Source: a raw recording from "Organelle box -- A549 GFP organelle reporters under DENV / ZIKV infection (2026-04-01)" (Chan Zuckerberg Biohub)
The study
Live human lung adenocarcinoma cells (A549), each well carrying one GFP-tagged organelle marker, were imaged every 6 h on a spinning-disk confocal, in uninfected, Dengue-virus and Zika-virus wells (two wells each). With the SEC61B marker (endoplasmic reticulum) there are 18 uninfected, 18 Dengue and 17 Zika fields.

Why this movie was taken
It is one field of the Zika condition, well A5, from a collection made to follow organelles and cell state over time with and without virus. It was not selected for any event. Left panel: SEC61B-GFP, but this channel was not recorded in any of the four frames, so its blackness says nothing about the cells. Right panel: label-free phase reconstructed from brightfield, one plane, grey. Four frames at 0, 6, 12 and 18 h after the first frame; 0.352 µm per pixel. Filming began a few hours after virus was added; exact delay and dose are not given. No channel shows which cells are infected. Cells can move, divide or detach unseen between frames, and drift and focus are uncorrected. Fields of one well may overlap and are not independent replicates.

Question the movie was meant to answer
Do the shape, number, spread or internal texture of cells in a Zika-virus well change over 18 h, and if so how and when?

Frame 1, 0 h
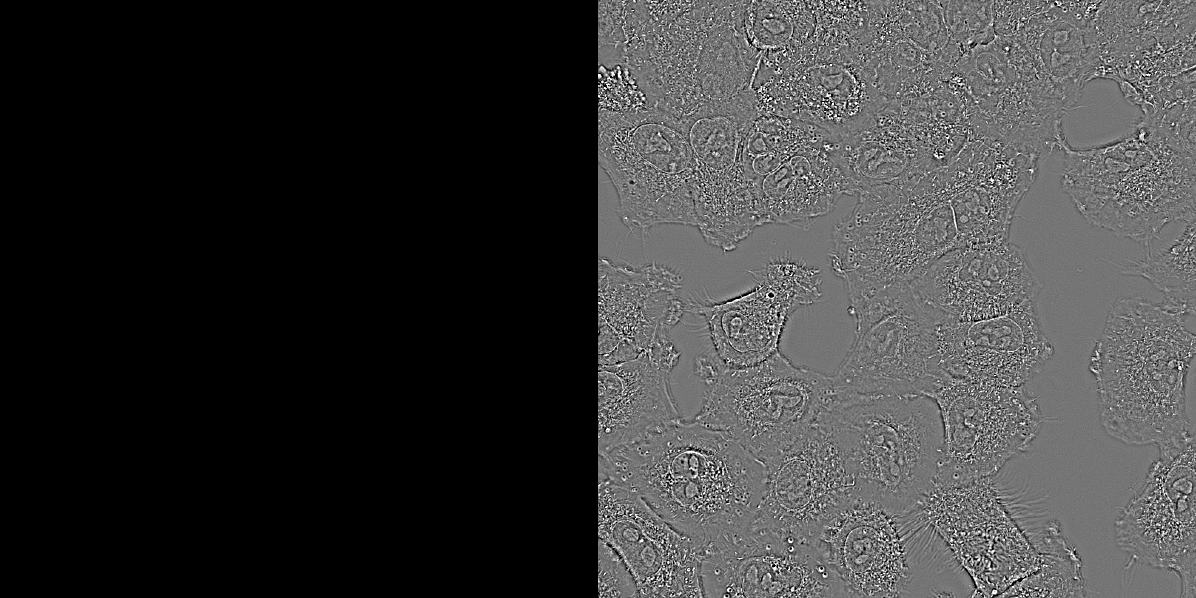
A549 cells are alveolar-type epithelial tumour cells that grow as a loosely joined, motile sheet, dividing into open space and bracing against one another and the substrate through actin and adhesions. Zika virus enters such cells by endocytosis. In other work its polyprotein is translated at the ER and inserted through the SEC61 channel, and its RNA replicates in vesicles of remodelled ER membrane; large ER-derived vacuoles and death can follow (PMC6971992). In A549 that death is slow: apoptosis is reported at 48 h after a high dose, while low doses left wild-type cultures confluent for six days (PMC7349056). This movie tests whether any of that shows as altered shape, number or texture; with the ER channel missing, only refractive-index contrast can report it.

A few hours after virus was added, the cells look mostly healthy. They lie flat and spread in a sheet with cell-free gaps over about 14% of the field. Their nuclei keep smooth envelopes and prominent nucleoli, and granules, probably mitochondria, lysosomes and lipid droplets, crowd around them while the peripheral lamella stays smoother. Along free edges, several cells extend fine filopodia or retraction fibres. One thick cell near the bottom bears a dense fringe and shows no clear nuclear envelope, so it has probably just withdrawn its margins, perhaps on entering mitosis. Near the centre two nuclei abut across a straight bright line, and a cell in the close-up has two nuclei or a lobed one, common enough in this line. One coarse, granular body at the left margin may be a rounded or dying cell. Nothing here identifies infected cells; early infection would probably be invisible anyway.

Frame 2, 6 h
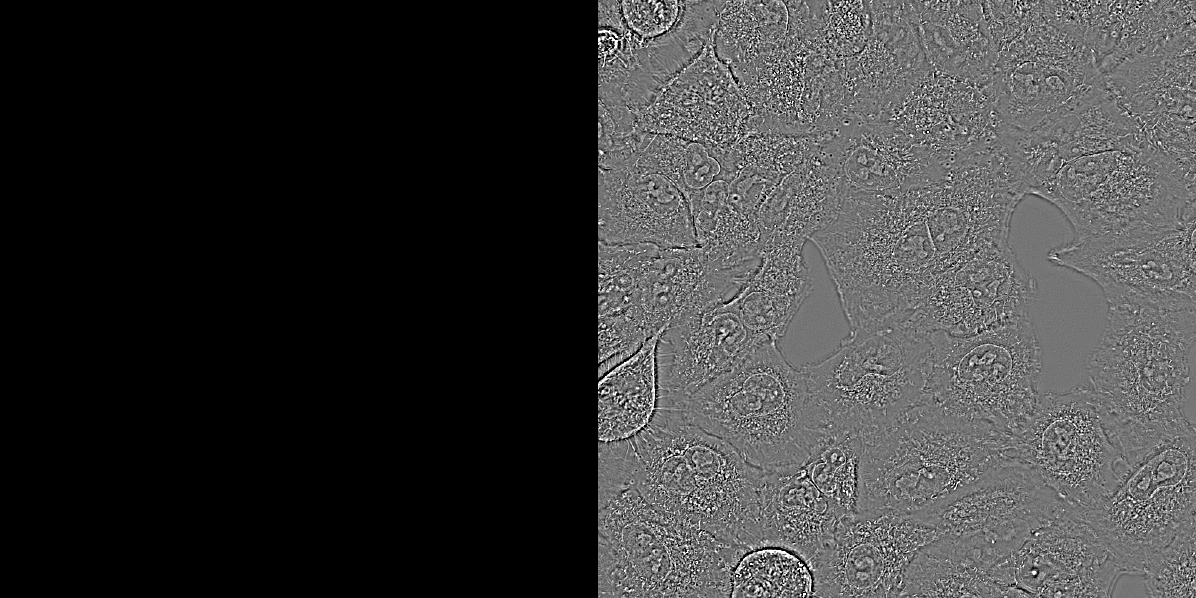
The sheet is still growing and spreading rather than falling apart. Cells have pushed lamellae into open space, cutting the cell-free area from about 14% to 4% of the field: the upper-right gap and most of the band across the left side have closed, and the long channel on the right has shrunk to a smaller hole. Actin-driven spreading probably did most of this, with division and cells moving in from outside the field adding to it. Two small, closely apposed cells in the lower left look like recent daughters, though no division was caught.

The fringed cell near the bottom has given way to flat, spread cells, so whatever withdrew there was not followed by lasting local loss. New retraction appears elsewhere: a teardrop-shaped cell at the left margin has pulled in, leaving fibres anchored around it, and thick, rounded cells, the upper-left one about 20 µm across, now lie at the bottom edge and upper left. Mitotic rounding is a likely explanation, but early detachment or virus-induced contraction remains possible. Beside the upper-left rounded cell sits a much smaller refractile sphere, roughly 12 µm wide, which is too small for a mitotic cell here and may be a dying cell or fragment. Most nuclei and perinuclear granules look unchanged, with no widespread vacuolation, which does not rule out infection.

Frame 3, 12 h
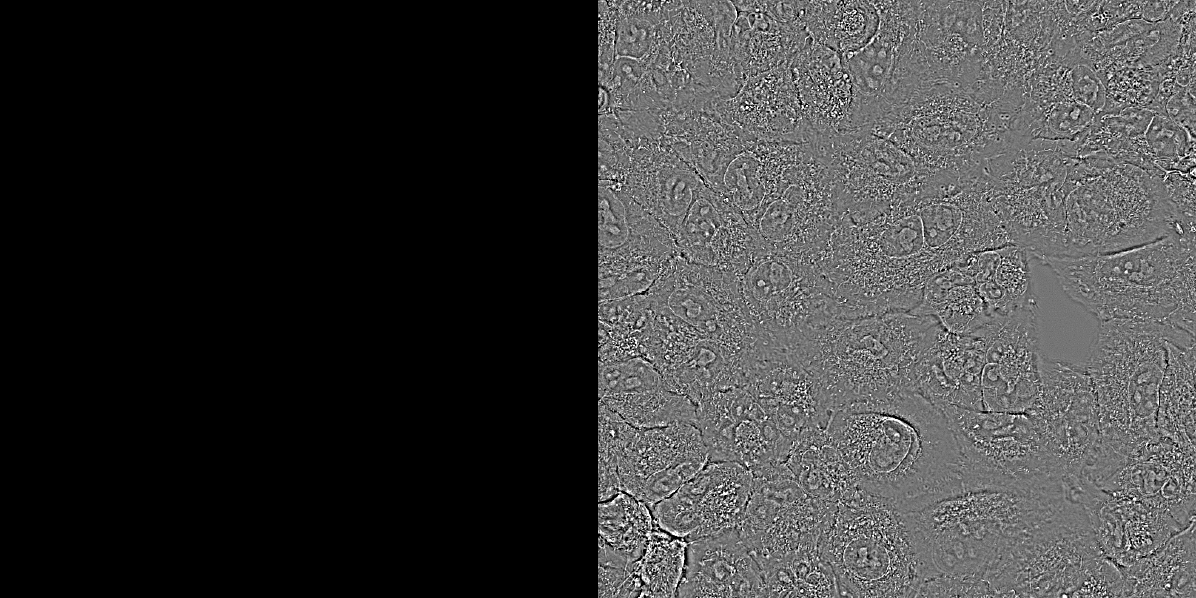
The sheet is closing into a nearly continuous, more crowded layer, so growth and spreading still outweigh any cell loss. Lamellae have sealed the central gap and the small one at the lower right, and have narrowed the last large hole to about 1% of the field. Nuclei have become clearly more numerous, from about 45 at 6 h to about 60 by eye. Left of the hole, two closely apposed groups with straight shared borders hold at least four nuclei where two larger cells lay at 6 h. They are probably recent daughters, although migration could also pack cells this way.

The teardrop cell and the rounded cells at the bottom and upper left are no longer recognizable, and flat cells mostly occupy their sites. At the upper-left site two flattened nuclei now lie side by side across a straight bright border. This favours mitotic rounding followed by division and respreading there, but detachment with replacement by neighbours cannot be excluded. Thick, contracted cells now lie in the lower-left corner, and one lower-central cell has a ridge curving around its nucleus within a smooth lamella, perhaps local contraction or cell overlap.

Near the centre the same two nuclei still abut across a straight bright line, as at 0 and 6 h, with one round nucleolus close to that line each time, supporting stable binucleation. Widespread vacuolation is still absent, which leaves infection undetermined.

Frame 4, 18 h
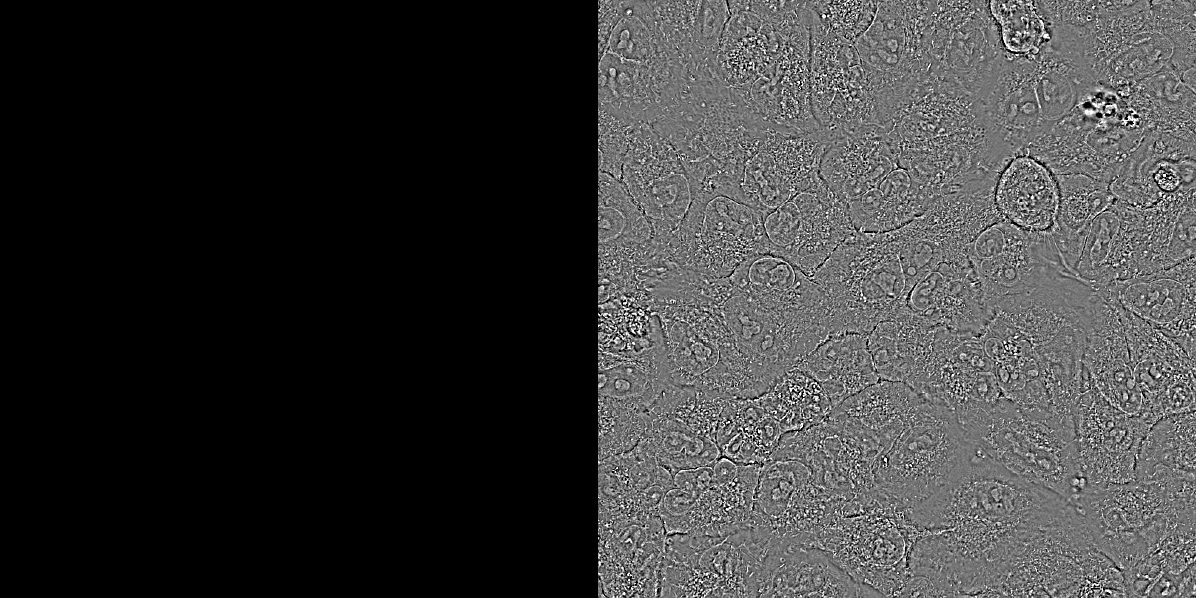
The sheet has now sealed: lamellae cover the last hole with a thin, faintly textured layer, so spreading and probably proliferation still outpace any loss. Near that site one cell has rounded up with a smooth outline, short peripheral spikes and long retraction fibres still anchoring it to the substrate. No nuclear envelope is visible inside it, which favours mitotic rounding, though neither chromosomes nor division are resolved.

The clearest signs of possible death are in the upper right. A knobbly, contracted body lies at the top edge, a cluster of strongly refractile vesicles sits beside a nucleus, and a compact granular sphere about 9 µm wide lies against another nucleus. These could be a dying cell, its fragments and an engulfed body, but vacuolation within a living cell could explain the cluster. A coarse, granular cell has also appeared at the left margin, either contracted or in early trouble. The contracted lower-left cells have given way to flat ones.

Most nuclei and granules still look ordinary. Uninfected fields of this experiment also contain rounded cells on retraction fibres, small refractile clusters and compact bodies lodged in cells. None of three examined had so strongly refractile a vesicle cluster at 18 h, but one cluster in one field cannot be attributed to Zika.

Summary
A549 cells maintain their sheet by balancing actin-driven spreading, adhesion, division and loss. Zika would use their ER to translate and replicate its genome, but with that marker missing only phase contrast reports cell state. At 0 h, flat cells with smooth nuclear envelopes and crowded perinuclear granules surround gaps covering about 14% of the field, and many free edges carry filopodia or retraction fibres. By 6 h, lamellae have closed most of the open space, leaving about 4%, while several cells are thick or contracted. At 12 h one hole remains, about 1% of the field, and small, closely apposed cells, some in pairs where single larger or rounded cells lay, suggest recent division, though migration could also have packed them. By 18 h the sheet is sealed and crowded, with more nuclei and smaller cell territories. Rounded or contracted cells come and go, consistent with mitosis and respreading, although detachment and replacement between frames would often look the same. Possible death appears at 18 h in the upper right, and single suspect bodies lie at the margins earlier, while most cells keep ordinary nuclei and granules.

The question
The movie answers partly. Spread and number clearly change: gaps shrink from 14% to 4%, 1% and none, and visible nuclei rise from roughly 37 at 0 h to about 45 at 6 h and 60 or more at 12 and 18 h. That is a by-eye count, uncertain by several nuclei, and migration contributes. Shape shifts from spread cells with free edges toward smaller, closely bordered cells, most clearly at 12 and 18 h. Internal texture stays broadly similar, with no widespread vacuolation. Coarse vesicles and compact bodies at 18 h are local exceptions. Three uninfected fields also fill in, from 37–41% open at 0 h to 1–7% at 18 h, and contain rounded cells, so none of these main changes is specific to virus. The 18 h field has more strongly refractile material than those controls, but it is also more crowded, and another field of the same well is close to the highest control. The movie cannot say whether Zika caused, slowed or failed to affect any of this, because infection is unmarked. Continued growth does not argue against infection either: in other work low-dose Zika left wild-type A549 cultures confluent for six days (PMC7349056).

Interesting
Many free edges along the wide gaps are fringed at 0 h, whereas the holes remaining at 6 h have smooth, mostly concave edges. The small enclosed holes at 0 h are already smooth and concave, so enclosure of the gap, more than time, may set the edge: cells may form tensioned actin arcs once a hole is small. The shape difference is clear, the mechanism a guess. Imaging actin and myosin, with laser cuts at the edge, would test it.

A central pair of nuclei abuts across the same straight bright line from 0 to 18 h, with one round nucleolus close to the line in every frame, suggesting stable binucleation after failed cytokinesis. I am moderately confident, because two tightly joined cells remain possible. Cells with two to four nuclei also occur in uninfected fields. Membrane and DNA dyes with frequent imaging would decide, and show whether it can divide.

At 18 h in the upper right, refractile vesicles lie beside one nucleus and a granular sphere against another. They could mean vacuolation, or death followed by engulfment by neighbours. Confidence is low. Viral envelope or double-stranded RNA staining, caspase and lysosome markers, and counts over many uninfected fields would separate these and test a link to infection.

